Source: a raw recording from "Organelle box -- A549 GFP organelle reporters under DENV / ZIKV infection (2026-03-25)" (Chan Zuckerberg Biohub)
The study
Live A549 human lung adenocarcinoma cells, each well carrying one GFP-tagged organelle marker (NPM1, H2BC21, ACTB, SLC3A2 or G3BP1), were imaged in 3D on an Andor Dragonfly spinning-disk confocal in two uninfected wells, a dengue-infected well and a Zika-infected well. The collection allows organelles and cell shape to be compared over time with and without virus.

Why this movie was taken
It is one field of an uninfected control well (B2) for the H2BC21 set; nobody chose it for what it shows. Left panel: GFP-tagged H2BC21, a chromatin marker, as the archive's maximum projection, which may not span the full cell depth; gamma 0.7, and the brightest parts can saturate. Right panel: the same field in label-free phase reconstructed from brightfield, one plane. Scale 0.353 µm per pixel. There are only 4 frames, at 0, 6, 12 and 18 h after the first, so cells can move, divide or detach unseen between frames. Contrast is fixed; bleaching, drift and focus are not corrected. No virus was added to this well, and no channel reports infection. Fields of one well may overlap and are not independent replicates.

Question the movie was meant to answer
Without virus, what do the nuclei, their chromatin and the cell layer look like over 18 h, and what, if anything, changes, as a baseline for the infected wells?

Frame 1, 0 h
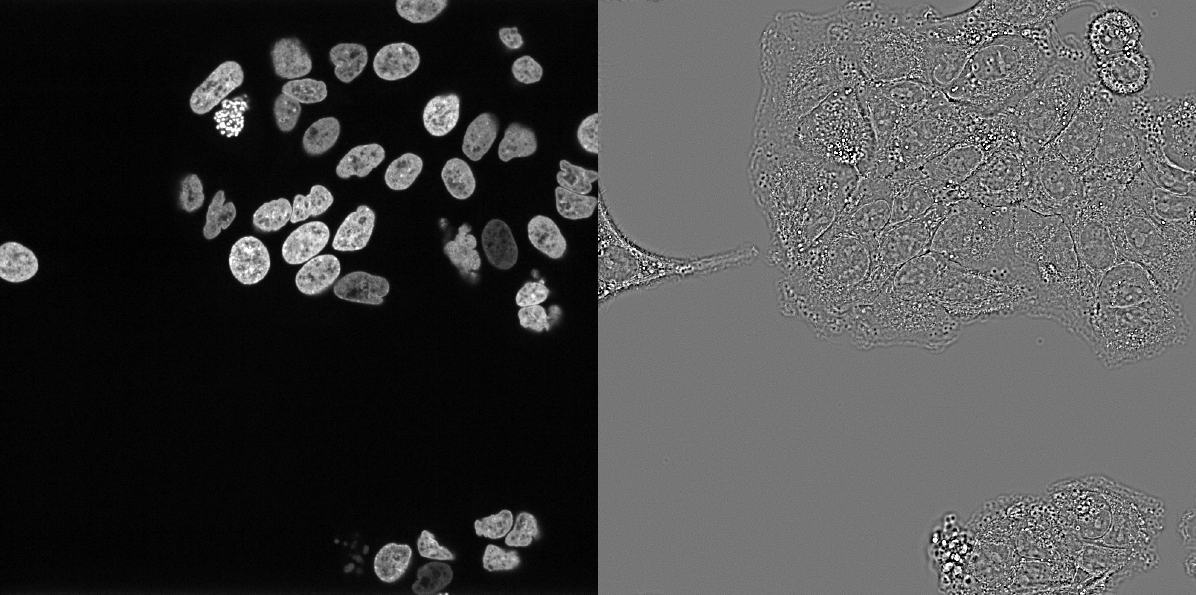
These are A549 cells, an epithelial lung cancer line, whose GFP-tagged H2B is built into nucleosomes and so reports where DNA is and how tightly it is packed. In interphase, chromatin fills the nucleus and is largely excluded from nucleoli; in mitosis it condenses into chromosomes, and in apoptosis it collapses and fragments. With no virus added, this well shows how much division, death and nuclear irregularity the line produces by itself.

The cells have formed a cohesive but subconfluent sheet with thin, spread edges, a smaller island, and a separate cell extending a long process toward the sheet, leaving bare substrate for growth. Most nuclei are in interphase, smooth ovals with mottled chromatin and dark gaps that are probably nucleoli. Their H2B brightness differs, likely through expression, DNA content or depth. Several nuclei are notched or lobed, and one has small chromatin bodies beside it, suggesting the aneuploid line's missegregation or early breakdown.

One cell has compacted its chromatin into very bright granules: prometaphase chromosomes or apoptotic fragments, which one frame cannot separate. A rounded pair with small nuclei may be new daughters or detaching cells. At the small island's edge, a vesiculated body with faint, scattered H2B is probably a dead cell, so death already belongs to the baseline.

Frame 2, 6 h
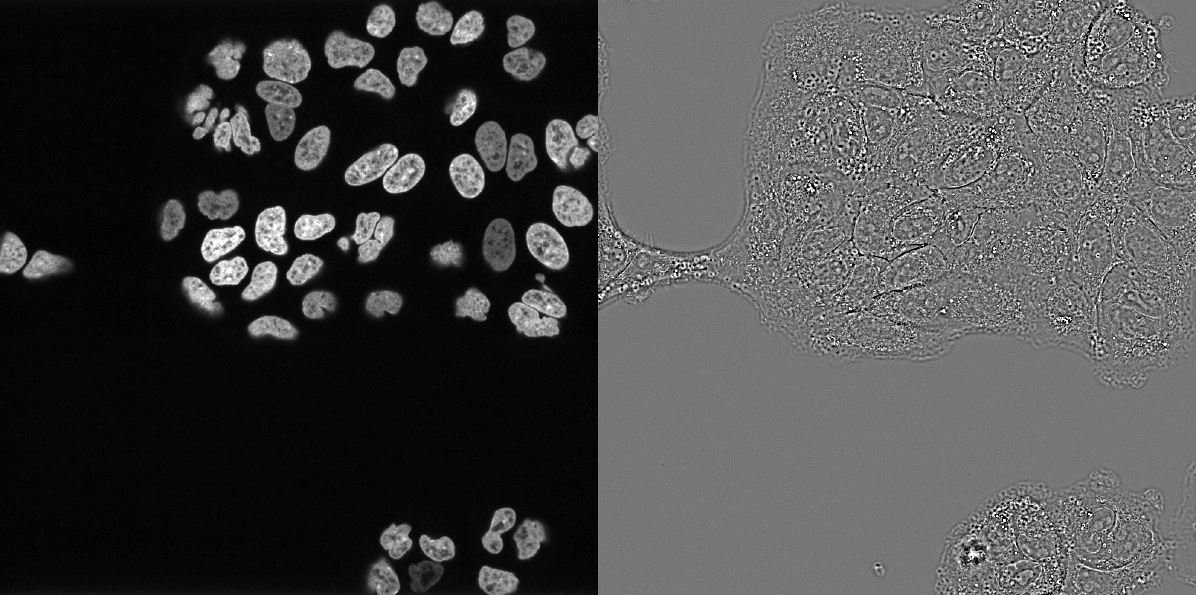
The sheet is growing, through divisions that fell between frames and probably some cells entering from the field edge. Nuclei have risen from about 40 to 50. The bright central group contains smaller nuclei, as expected of recent daughters, and a dim nucleus at the lower margin has been replaced by two of about half its area. The rounded pair has flattened somewhat, with larger interphase nuclei, so they were probably new daughters rather than detaching cells.

Where chromatin was condensed into granules, several small and lobed nuclei now show ordinary mottled texture. If these descend from that cell, it was mitotic, since apoptotic chromatin would not decondense. It probably missegregated or slipped out of mitosis, re-forming nuclear envelopes around scattered chromosome groups, but neighbours could have contributed. A three-part nucleus with a micronucleus-like body elsewhere adds to this uninfected irregularity.

The outlying cell's process now meets the sheet, and two nuclei lie there, through division or arrival. In the small island, two smaller nuclei lie where one large round nucleus was, probably daughters, making seven. The dead body's scattered H2B has gone from its edge. A compact refractile cluster within the island may be engulfed remains, but detachment is equally possible.

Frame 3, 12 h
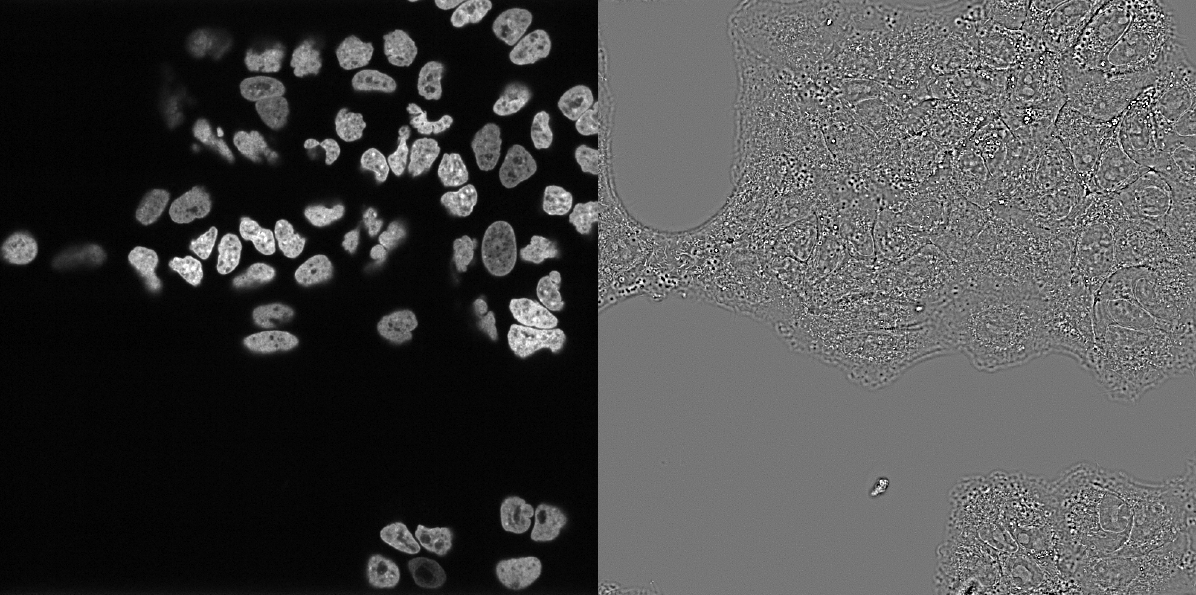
The sheet keeps proliferating and spreading. In its middle, three or four large, evenly mottled nuclei have been replaced by about eight smaller ones, probably the daughters of divisions completed between frames. Large nuclei like those would fit late-cycle cells. Several presumed daughters are misshapen, one dumbbell-like and one a chain of lobes, again suggesting that lagging or scattered chromosomes distort the re-forming nuclear envelope. The multipart nucleus below them stays split but uncondensed, so its cell apparently survives this irregularity. A large, dim nucleus nearby has not divided, but it has enlarged and brightened while two neighbours did not, so it is probably accumulating tagged H2B as it grows.

The lower margin has advanced and the thin bridge to the outlying cell has become a broad band of cytoplasm. Nuclei at the upper left look dim and blurred beneath an intact layer, more likely through depth than chromatin loss.

The small island still has seven nuclei in view, so it has spread without a net gain, and it now joins cytoplasm at the field edge. Its refractile cluster has left its former place, but a similar refractile patch lies at the field's lower edge and is probably the same remains, displaced rather than digested. No nucleus shows clear apoptotic collapse.

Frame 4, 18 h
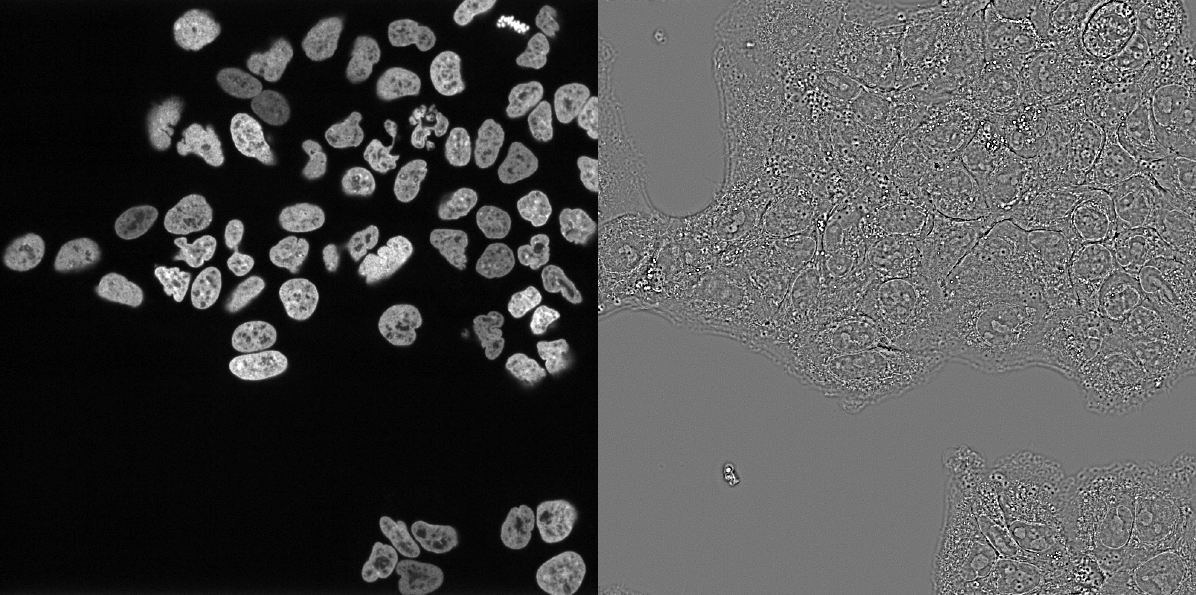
The sheet is still proliferating. The large, dim nucleus that had not divided at 12 h has been replaced by two smaller nuclei, still dimmer than most, almost certainly its daughters. Nearby, two large bright nuclei have given way to four smaller ones, probably through two more divisions. Near the top edge, one cell has rounded up, its H2B condensed into a very bright, compact, plate-like mass; its intact outline favours prometaphase or metaphase over apoptosis. It lies where one of the former rounded pair was, so it may be a daughter from the start of the movie dividing again about 18 h later, though its identity is not certain.

Nuclear irregularity also persists. One misshapen nucleus holds a lobe by a thin chromatin strand, another is drawn into two bodies joined by a strand, and the chain of lobes probably became the ring of separate bodies. These remain textured rather than collapsed, favouring micronucleation, though refractile granules beside the ring leave early death possible.

The blurred upper-left nuclei are now bright, supporting depth rather than chromatin loss, although one is still soft-edged. The small island still has seven nuclei, but its margin and the sheet's have crept closer, to under 20 µm at the narrowest. No clear apoptotic collapse appears, so uninfected growth includes both mitosis and abnormal nuclei.

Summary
Uninfected A549 cells grew and spread as an epithelial sheet for 18 h, while H2B reported their chromatin state. By rough count, nuclei in the field rose from about 40 to 70, and cell cover from about 50% to 68% of the field. Much of this came from unseen divisions, inferred where large nuclei were replaced by smaller ones, although cells also crossed the field edge. At 0 h most cells were in interphase, one had scattered, condensed chromatin, and a dead body sat beside the small island. By 6 h a rounded pair had flattened with interphase nuclei, and lobed nuclei lay where the condensed chromatin had been. The outlying cell's process reached the sheet by 6 h and became a broad cytoplasmic bridge by 12 h. Several central cells had probably divided by 12 h. At 18 h one rounded cell held plate-like chromatin, the clearest mitosis seen. Misshapen and multipart nuclei appeared throughout, most with interphase texture. The small island spread, with six whole nuclei in view at 0 h and seven from 6 h on.

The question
Partly answered. Without virus, this field shows a cohesive, growing sheet whose nuclei mostly keep mottled interphase chromatin with dark gaps, probably nucleoli (all frames). What changes is nuclear number and crowding, the sheet's margin (0 to 18 h), and individual nuclei passing through division (18 h, and inferred at 6 and 12 h). The baseline also includes one probable dead body (0 h) and lobed, fragmented or micronucleus-like chromatin (all frames), so such shapes alone should not be read as viral damage. Two fields from the other uninfected well also contain lobed nuclei and plate-like mitotic chromatin. Six-hour gaps hide fates, one field cannot give rates, and focus differences, clearest at 12 h, make H2B intensity unreliable between frames. Nothing here shows what infection changes.

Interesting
1. The cell with scattered chromatin at 0 h may have left the lobed, multipart nuclei seen there at 6 h. Irregular nuclei remained at 12 and 18 h, but the small separate bodies were no longer visible at 18 h. This could mean survival after failed chromosome segregation; in RPE-1 cells, slipping out of mitosis produces strongly misshapen nuclei [PMC13672370]. Confidence is moderate to low, because descent is unseen. Imaging every 5 min with a tubulin marker would test it, with p53 reporters showing whether descendants arrest.

2. A bright nuclear pair near the lower right of the sheet, small and blebbed at 0 h, enlarged by 12 h and had become four smaller nuclei by 18 h. At 6 and 12 h they seem to share one cell outline. They could be synchronised sisters or a binucleate cell that divided multipolarly. Confidence is moderate for division and low for binucleation. Membrane and centrosome markers would distinguish these.

3. The small island gained only one whole nucleus, by 6 h and probably by division, while the sheet gained many. Local density, clonal differences or balanced division and loss could explain this. Confidence is low with seven nuclei and a field edge. FUCCI (cell-cycle reporter) tracking of many islands would test it.

